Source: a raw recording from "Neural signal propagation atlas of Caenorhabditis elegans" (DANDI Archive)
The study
The authors stimulate head neurons of C. elegans one at a time with light while imaging calcium across the head, to measure how activity passes from each neuron to the others and compare this with the anatomical wiring.

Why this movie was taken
It is one excerpt of many recordings (113 wild-type-background animals) collected for that atlas, not chosen for what it shows. Worm 79 is an immobilized, awake L4 larva, strain AML462, with nuclear GCaMP6s (brighter when calcium rises) and the light-activated actuator GUR-3/PRDX-2 in its neurons. Left: fluorescence; small spots are neuronal nuclei, much larger blobs probably not neurons. Right: change relative to the first 7 s, orange up, blue down, saturating at ±83%; each frame is averaged with the one before. Movement gives paired orange and blue edges. A ring marks the two-photon aim from 3 s before a pulse, red during it. Pulses: AVJL, 7.6-8.1 s; AIYR, 38.4-38.9 s. A flash only during a pulse can be laser artefact. Each frame is a maximum projection of about 25 planes, so depth is lost; 2 volumes/s, 0 to 58.99 s. Motion and bleaching are uncorrected; orientation may be rotated or mirrored; scale not recorded.

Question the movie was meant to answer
Does calcium change in the targeted neuron or in other neurons around each stimulation, and if so where, when and in which direction?

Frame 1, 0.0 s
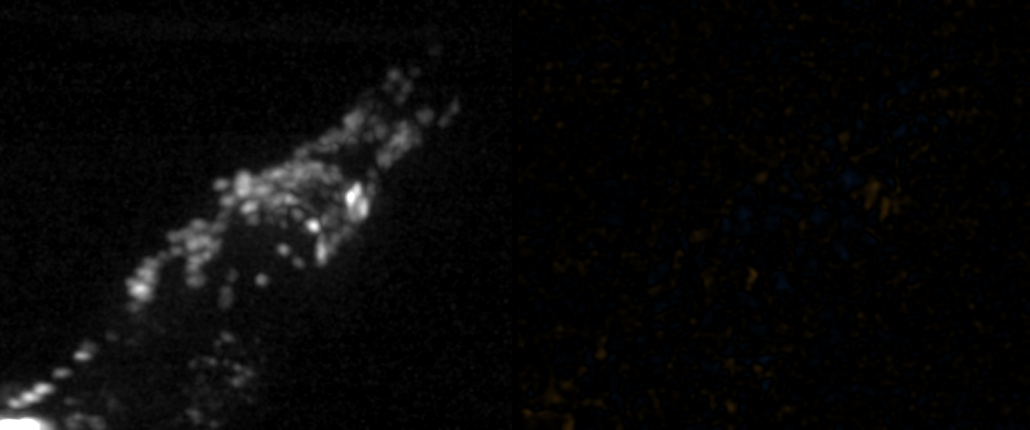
The head nervous system of this immobilized L4 larva is at its pre-stimulus baseline. Its neurons lie in ganglia around the pharynx and exchange signals in the nerve ring through chemical synapses, gap junctions and, more slowly, neuropeptides. The densest group of nuclei is probably the ganglia around the ring. The tapering end is probably the nose, and the string of nuclei at the opposite end probably leads into the ventral cord. The very large bright body at that end is unlikely to be a neuron.

Most worm neurons signal with graded voltage changes. Depolarization opens calcium channels, and nuclear GCaMP6s follows the resulting rise with some lag. Light acting on GUR-3/PRDX-2 should depolarize AVJL first and later AIYR. AIYR is an interneuron that receives thermosensory and chemosensory input and, in other work, promotes forward runs. Excited partners should brighten and inhibited ones dim, if their resting calcium leaves room to fall.

No neuron is being targeted yet. The nuclei differ in brightness, but this may reflect GCaMP expression as much as resting calcium. Deviations from baseline are faint, scattered and of both signs, with no coordinated group, which fits noise, slight movement or small spontaneous fluctuations in an awake network.

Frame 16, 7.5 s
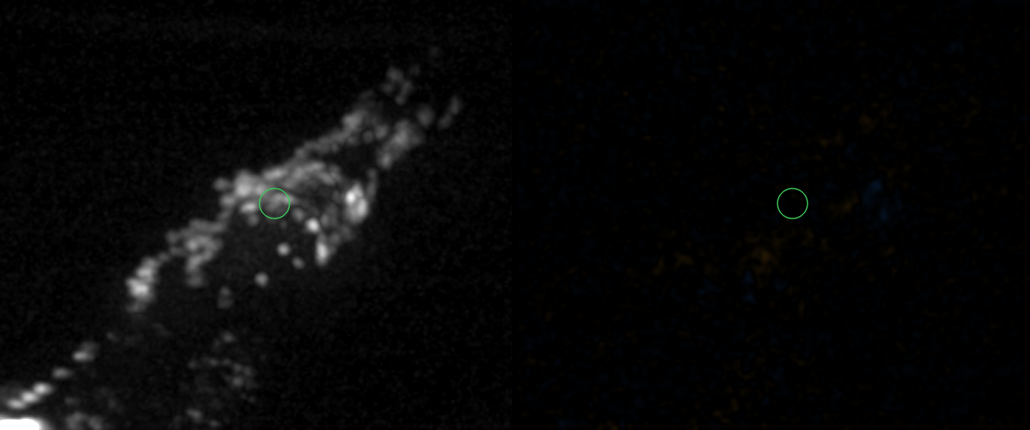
AVJL and the rest of the head network still show no response as AVJL's pulse begins; the depth sweep that starts at 7.5 s runs past the laser's onset at 7.6 s. AVJL is an interneuron whose cell body lies in the lateral ganglion and which, in other work, sends its process through the nerve ring into the ventral cord. The nuclei inside the aiming ring sit among crowded neighbours, and AVH lies at almost the same position as AVJ [PMC8479555]. They hold their baseline calcium, so AVJL shows no rise ahead of the light. A first faint glow over the nucleus-poor tissue beside the ring is best read as laser light entering this sweep.

Elsewhere, the ventral-cord string dims faintly around 4 s, brightens at 6 s and is back near baseline by 7.5 s. Several nuclei changing together and reversing within seconds suggests slight body movement or focus, though weak shared motor activity is possible. The bright nuclei on the nose side of the ring slide steadily, from about 9% above their average to about 9% below it, which could be a slow calcium fall or small movement; other nuclei do not fade with them, so bleaching alone is unlikely. These drifts predate the pulse, so they cannot be responses to AVJL, and anything similar afterwards should be treated cautiously.

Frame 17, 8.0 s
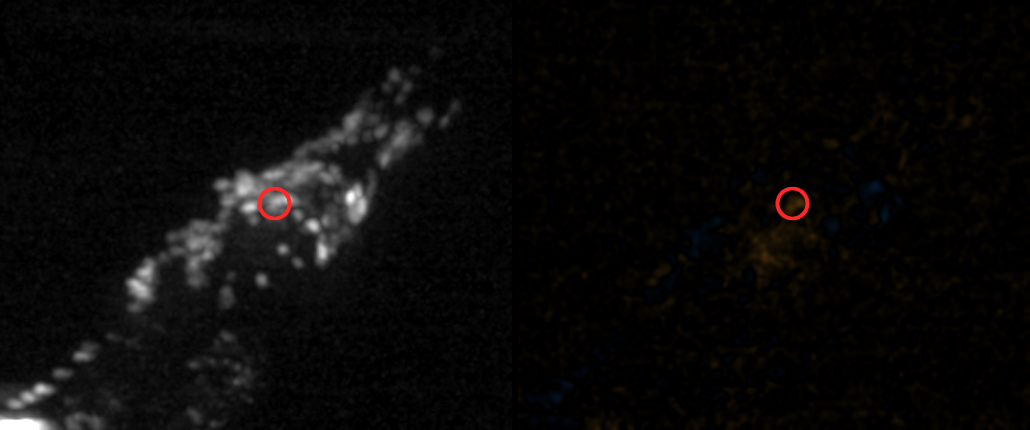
AVJL is now being illuminated, about 0.4 s into its pulse, and light acting on GUR-3/PRDX-2 should be starting to depolarize it. The nuclei inside the ring are slightly brighter than baseline, which could be the first calcium entering AVJL. However, the actuator, calcium entry and nuclear GCaMP6s each add delay, and averaging with the previous frame would weaken a real rise.

Laser light is at least as good an explanation, because a hazy brightening also covers the tissue beside the ring, where few nuclei lie, and the background rises faintly across the field. Calcium in a neuron should follow the outline of its nucleus. If AVJL has truly responded, its signal should outlast the pulse while the haze vanishes.

No partner neuron shows a clear response. The nuclei on the nose side of the ring stay slightly dim, as they were before the pulse, and the faint dimming in the ventral-cord string is within its earlier drift, so neither is evidence of inhibition by AVJL.

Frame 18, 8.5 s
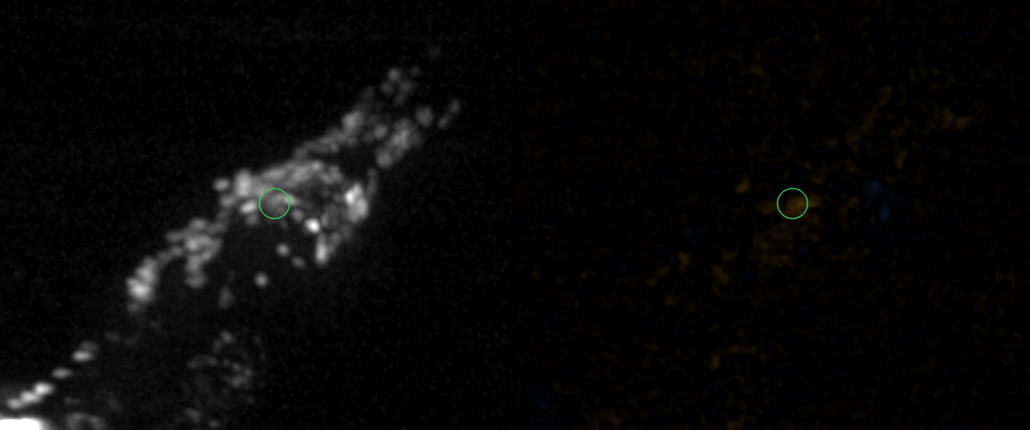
AVJL may be starting to respond, but this is not yet secure. The pulse ended about 0.4 s ago. The haze over the nucleus-poor tissue beside the ring has largely gone, which supports the earlier reading that it was laser light. A small nucleus-sized brightening on the nose side of the aiming ring has not faded with it, as expected if depolarization has let calcium into AVJL and nuclear GCaMP6s is reporting it with a lag. Against this, the nuclei within the ring look dimmer than during the pulse, and averaging carries some of the laser-lit frame into this one. In such a crowded spot, the signal could also come from a neighbour.

No partner neuron has clearly responded. The bright nuclei on the nose side of the ring remain slightly low, continuing their pre-pulse drift. One isolated nucleus between them and AVJL has only returned from slightly dim to near baseline, and the ventral-cord dimming has eased, so neither is evidence of signalling from AVJL.

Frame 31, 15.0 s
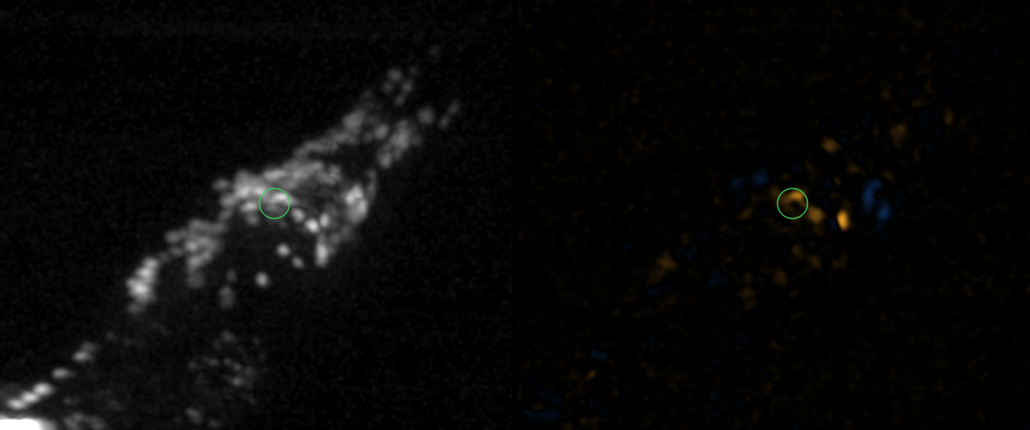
A small group of neurons at and noseward of AVJL's aim point is now gaining calcium, in a rise that began about 3 s after the pulse ended. The flash inside the ring vanished with the light, so that part was laser; only a faint rise at and just outside the ring's nose-side edge outlasted it. From about 10.5-11 s a nucleus in the nose-side part of the ring climbs, to roughly 60-75% above baseline by 14.5-15 s. The nucleus farthest toward the nose starts at about 11-12 s and rises most, nearly doubling by 14.5 s, and the one between them follows from about 13.5 s. A fainter nucleus still nearer the nose, off this row, also rises from about 13.5 s. None has a matching dim edge and the tissue shifts far less than a nucleus width, which favours calcium entry over sideways movement, though depth changes remain possible.

The lag does not exclude direct activation by light. In other recordings of this dataset, neurons at the aim point usually begin to rise 2-6 s after the pulse, so slow signalling by GUR-3/PRDX-2 is a good explanation for the rise in the ring. The nuclei outside it may be partners reached through synapses, gap junctions or peptides, or part of a spontaneous event. Crowding prevents naming the ring nucleus AVJL. The nose-side nuclei that were falling before the pulse continue slowly downward, so they give no clear evidence of inhibition.

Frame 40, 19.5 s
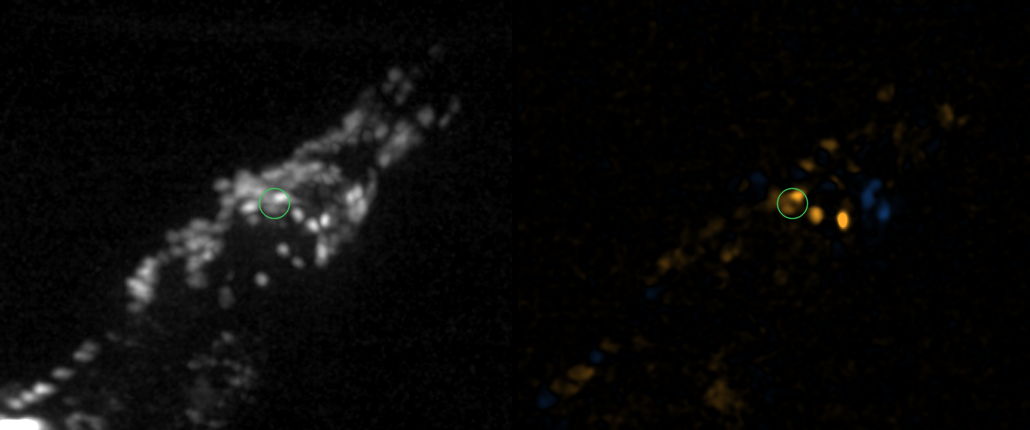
The small group of neurons at and just noseward of AVJL's aim point now holds high calcium, and all its members have risen further. The nucleus farthest toward the nose reaches about two and a half times its baseline by 18-19.5 s. Its middle neighbour dips at 15.5-16 s, then climbs to a clear rise by 18 s and largely keeps it. The signal at the ring's nose-side edge strengthens from about 16.5 s to about twice baseline, and a weaker rise appears nearer the ring's centre.

Several seconds of elevation confined to nuclei makes a passing focus change less likely and suggests prolonged depolarization. A slow climb peaking 10-12 s after the pulse is also what aimed neurons show in other recordings of this dataset, so AVJL's own response is a likely part of it. These cells may share synaptic or gap-junction input, but one trial does not show that AVJL drives the others, and crowding prevents assigning the ring signal to AVJL.

The dim nose-side nuclei keep sliding at about their earlier pace, which argues against new inhibition. A much larger body near the ventral-cord end begins to brighten at about 19 s and is nearly twice its baseline by 19.5 s. Its size makes it probably non-neuronal. Faint paired changes in the ventral-cord string fit slight movement.

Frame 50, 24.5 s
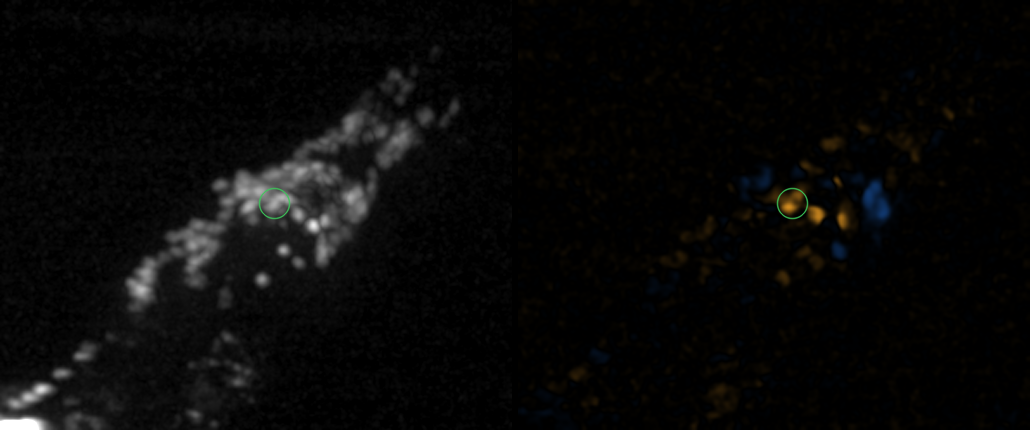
The active group beside AVJL's aim point is staying active, but its members are now following separate courses. The farthest noseward nucleus loses about half of its rise by 24.5 s, so its depolarization is probably easing as calcium is pumped out. Its middle neighbour dips around 20.5-21.5 s, then recovers and stays high. Within the ring, the nose-side signal peaks at about 19.5-20 s and fades, while one nearer the centre strengthens. A rise peaking about 12 s after the pulse and then decaying slowly fits a light-driven cell at the aim point, as in other recordings of this dataset. The later, separate course of the ring centre suggests a second cell with its own input, or spontaneous activity.

A nucleus beside the weakening cell dims from about 20 s and is about a third below baseline by 24.5 s, a candidate fall in calcium. Starting 12 s after the pulse, it is weak evidence for inhibition by AVJL. The nose-side group is lower and looks broader at 24.5 s, but the active nuclei also smear then, so slight movement or a focus change may contribute to its outline.

The large, probably non-neuronal body reaches about twice its baseline at 20.5-22 s and has lost more than half of that rise by 24.5 s. The tissue immediately around it hardly changes, which favours a calcium transient in the body over a focus shift.

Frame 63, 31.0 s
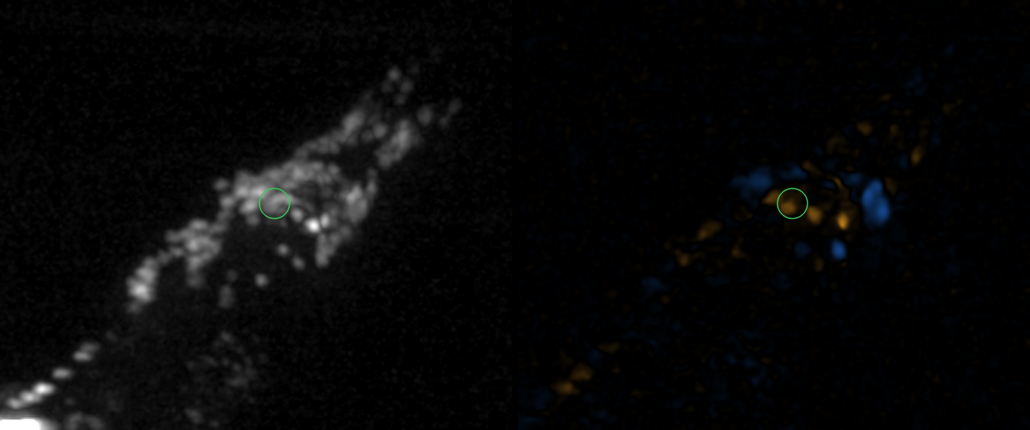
The neurons beside AVJL's aim point stay in a prolonged active state, now more than 20 s after its pulse. The nucleus near the ring's centre and the middle neighbour hold high calcium until 30 s, while the ring's nose-side nucleus fades further. The farthest noseward nucleus stops declining and keeps a clear rise, so my suggestion that its depolarization was ending was premature. A weaker rise persists just tailward of the ring. Such a plateau probably needs continuing input or intrinsic persistent activity. Its length does not separate stimulation from a spontaneous state, because aimed neurons in other recordings of this dataset can also stay high for tens of seconds.

The nucleus that began dimming at about 20 s falls further, to about half its baseline, while the larger nose-side group slides on to about 40-45% below. Lasting inhibition or withdrawn excitation could explain the former, but its late onset gives no direct link to AVJL.

At 31 s the ring signal and middle neighbour weaken abruptly, just as the isolated nuclei dim and the ventral-cord string changes. This suggests slight movement or a focus change rather than a shared calcium fall.

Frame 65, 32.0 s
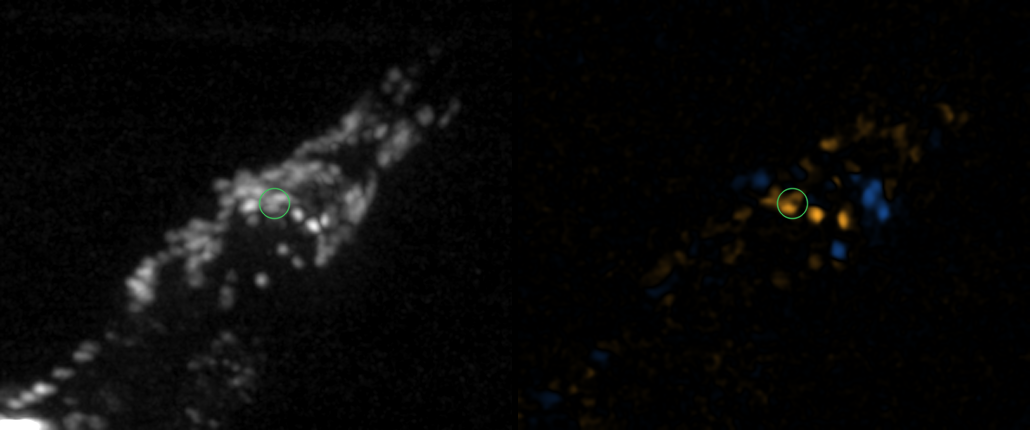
The active neurons beside AVJL's aim point are still in their plateau, and the abrupt weakening at 31 s was not a real end to it. The ring signal and the middle neighbour regain brightness over 1 s, the neighbour most clearly, while the farthest noseward nucleus stays high throughout. Over the same second an isolated nucleus goes from dim to near baseline, others turn slightly bright, and the ventral-cord string loses its brightening. Unrelated cells reversing together supports slight movement or focus change, and calcium is unlikely to have been cleared and restored so fast in so many nuclei.

The nucleus that dimmed from about 20 s and the larger nose-side group stay low despite this shift, so their decreases are less easily explained by the same movement. Bleaching cannot account for them either, because most other nuclei keep their brightness; sustained low calcium is plausible. The dim patch tailward of the ring shrinks with the shift, so its size was partly displacement. Part of it remains, at a nucleus that has been slowly fading since about 11-12 s and is now about 30% down, another candidate decrease. Scattered faint brightening toward the nose is probably movement. The plateau, now 24 s after AVJL's pulse, may continue a light-driven response, but nothing in this second tests that.

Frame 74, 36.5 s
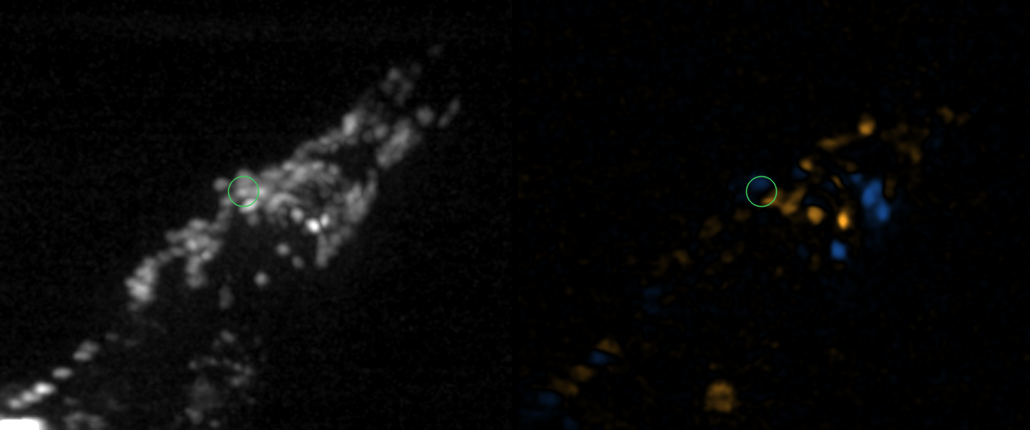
The network is still in its plateau as the aim moves to AIYR, about 2 s before that pulse. The neurons at AVJL's former aim point and the two noseward of it keep high calcium. The latter two weaken around 33-34 s and recover by 35-36 s, so depolarization probably continues through small fluctuations or slight movement. The dimmed nucleus and nose-side group stay low.

AIYR therefore starts from an already active network, and these cells cannot later count as its responders merely because they are bright. Inside the new ring one nucleus has lost about 30% of its signal over the preceding 25 s, whereas the nucleus beside it has stayed at baseline. The decline predates the aim change, so it cannot be a response to AIYR's light.

By 36.5 s a nucleus toward the nose, slightly raised since 34 s, brightens further, a possible spontaneous rise. The large, probably non-neuronal body near the ventral-cord end also brightens abruptly, for the second time, about 17 s after it began its first rise. Repetition confined to the same body, with the surrounding tissue barely changed, favours its own calcium transient over a focus shift. Neither event can be caused by AIYR's light.

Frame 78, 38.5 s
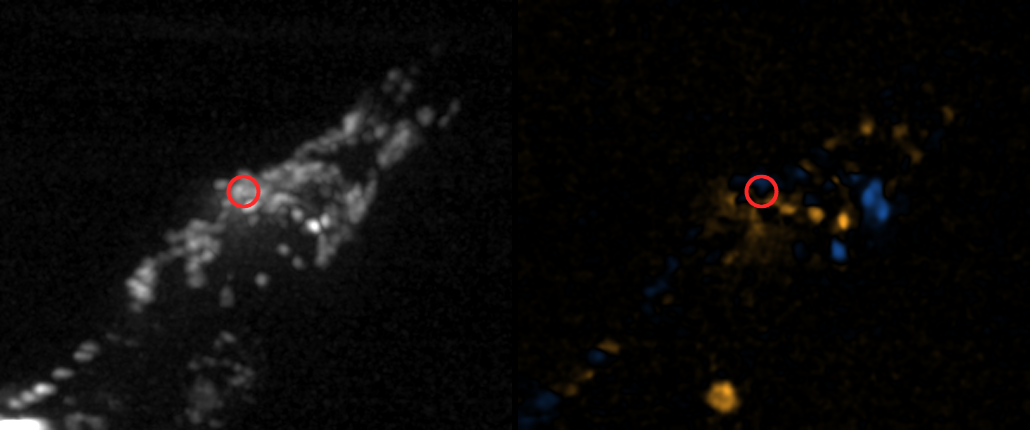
AIYR is now receiving light, about 0.1 s into its pulse, so GUR-3/PRDX-2 has had almost no time to depolarize it and no calcium response is readable yet. The new brightening is a diffuse haze over tissue tailward of the ring and across the nucleus-poor region beside it. It resembles the haze during AVJL's pulse, so it is most likely laser light. The nucleus in the ring that has been fading since about 11-12 s appears less dim, but added light could mask it.

The plateau neurons near AVJL's former aim point stay high, and the middle one peaks at 38 s, before the pulse. The low nose-side nuclei remain low, so the network's prior state continues.

The nucleus toward the nose drops by 37.5-38 s and is partly back at 38.5 s, a brief fluctuation or movement. The large, probably non-neuronal body brightens further and then holds at about three times its baseline, higher than in its first rise. It began more than 2 s before AIYR's light and so is not a response to it.

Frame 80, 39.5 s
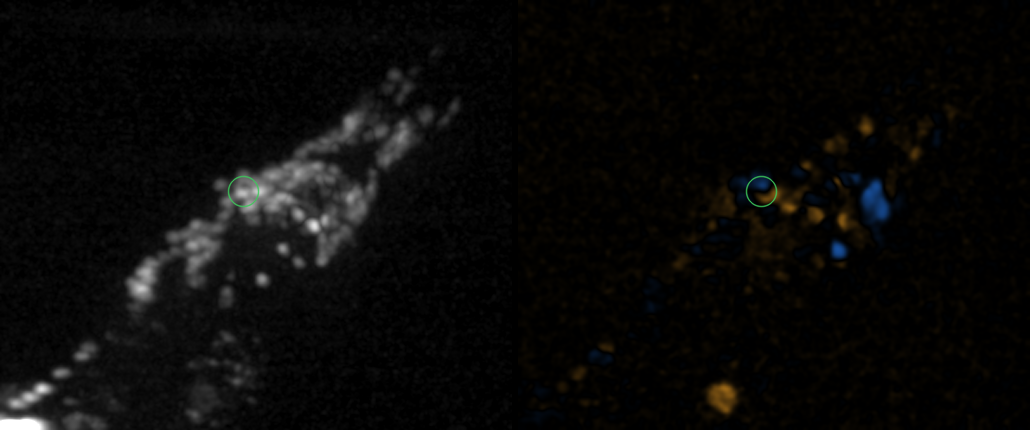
AIYR has finished its pulse, about 0.6 s ago, without a secure calcium response. The haze over the tissue beside and tailward of the ring peaks at 38.5-39.0 s and has mostly collapsed by 39.5 s, which supports the laser-light reading; the faint remainder fits averaging with the previous frame. Inside the ring, a bright crescent on one side, about 20% above baseline, remains while the haze fades, so early calcium entry into AIYR or a neighbour is possible. However, the already dim nucleus opposite it looks slightly darker at the same time and the tissue shifts a little around the pulse, so slight movement could produce the pair. A true response should keep growing once the tissue settles.

The plateau neurons near AVJL's former aim point have weakened since 38.5 s, most clearly the farthest noseward one. AIYR could be inhibiting them or withdrawing excitation, but they dipped similarly at 33-34 s without stimulation, so spontaneous fluctuation is a sufficient explanation. The low nose-side nuclei are essentially unchanged. The large non-neuronal body is already falling, having lost over a third of its rise in a second, which looks like the end of its second transient.

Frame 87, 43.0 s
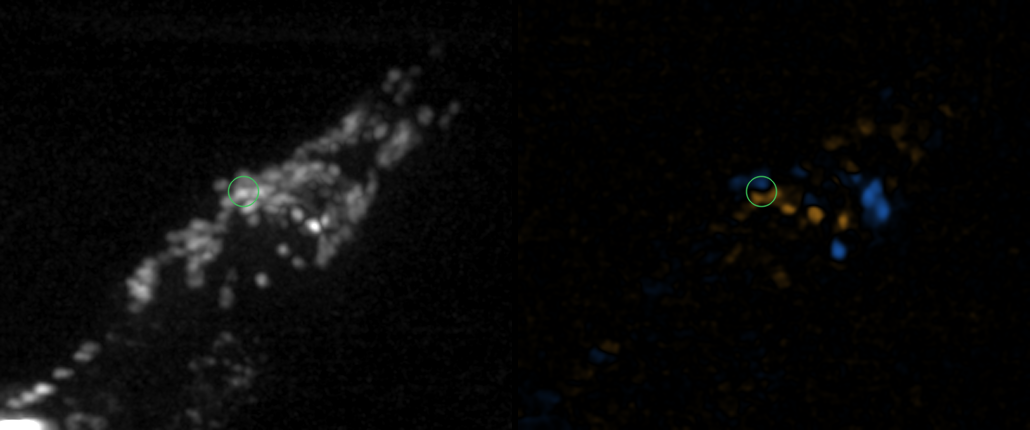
A neuron at AIYR's aim point is now beginning to gain calcium, about 3-4 s after its pulse. The bright crescent inside the ring stays only about 10-20% above baseline until 41.5 s, which slight movement could still mimic. At 42 s it steps up to nearly 50% above baseline and holds there through 43 s, broadening to the size of a nucleus. The dim nucleus opposite it does not darken as this happens, and the tissue hardly shifts, so displacement cannot explain the step; depolarization probably does. The delay falls in the 2-6 s range in which aimed neurons usually begin to rise in other recordings of this dataset, so AIYR responding slowly to light is the leading explanation, although crowding leaves a neighbour possible.

The two more noseward plateau neurons regain calcium by 40-41 s, then weaken again, the farthest most clearly. This argues against an immediate, sustained inhibition by AIYR and fits continued fluctuation in an active network. The low nose-side nuclei stay low, with no new fall to attribute to AIYR.

The large, probably non-neuronal body fades over about 4 s from 38.5 s and is near baseline by 43 s, while the tissue around it remains visible, completing a second transient of about 7 s.

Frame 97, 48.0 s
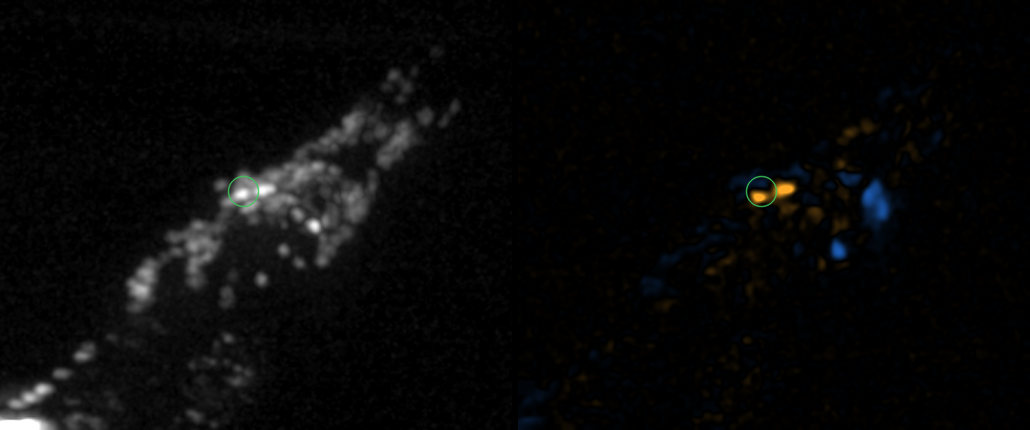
Two neurons at AIYR's aim point are now strongly raising their calcium, about 4-9 s after its pulse. The nucleus inside the ring climbs from its first step to more than twice its baseline by 45-45.5 s and then levels off. A neighbour just noseward of the ring follows about 1 s behind and is still climbing at 48 s, also past twice baseline. The dim nucleus beside them does not darken and even recovers slightly, so displacement cannot explain this rise; depolarization probably can.

The first is probably AIYR, or a neighbour also caught by the light, responding slowly: the site was flat for 38 s before the pulse, and the delay and shape match those of aimed neurons in other recordings of this dataset. The second could be a partner recruited through synapses or gap junctions, or another cell reached by the light. A spontaneous shared event is less likely but not excluded by one trial, and crowding leaves the identities open.

The farthest noseward plateau neuron loses most of its calcium rise between 43.5 and 48 s, as the new pair comes on, while its middle neighbour fluctuates and ends lower. Opposing network states or inhibition might link these changes, but this plateau was already waning. The low nose-side nuclei stay low.

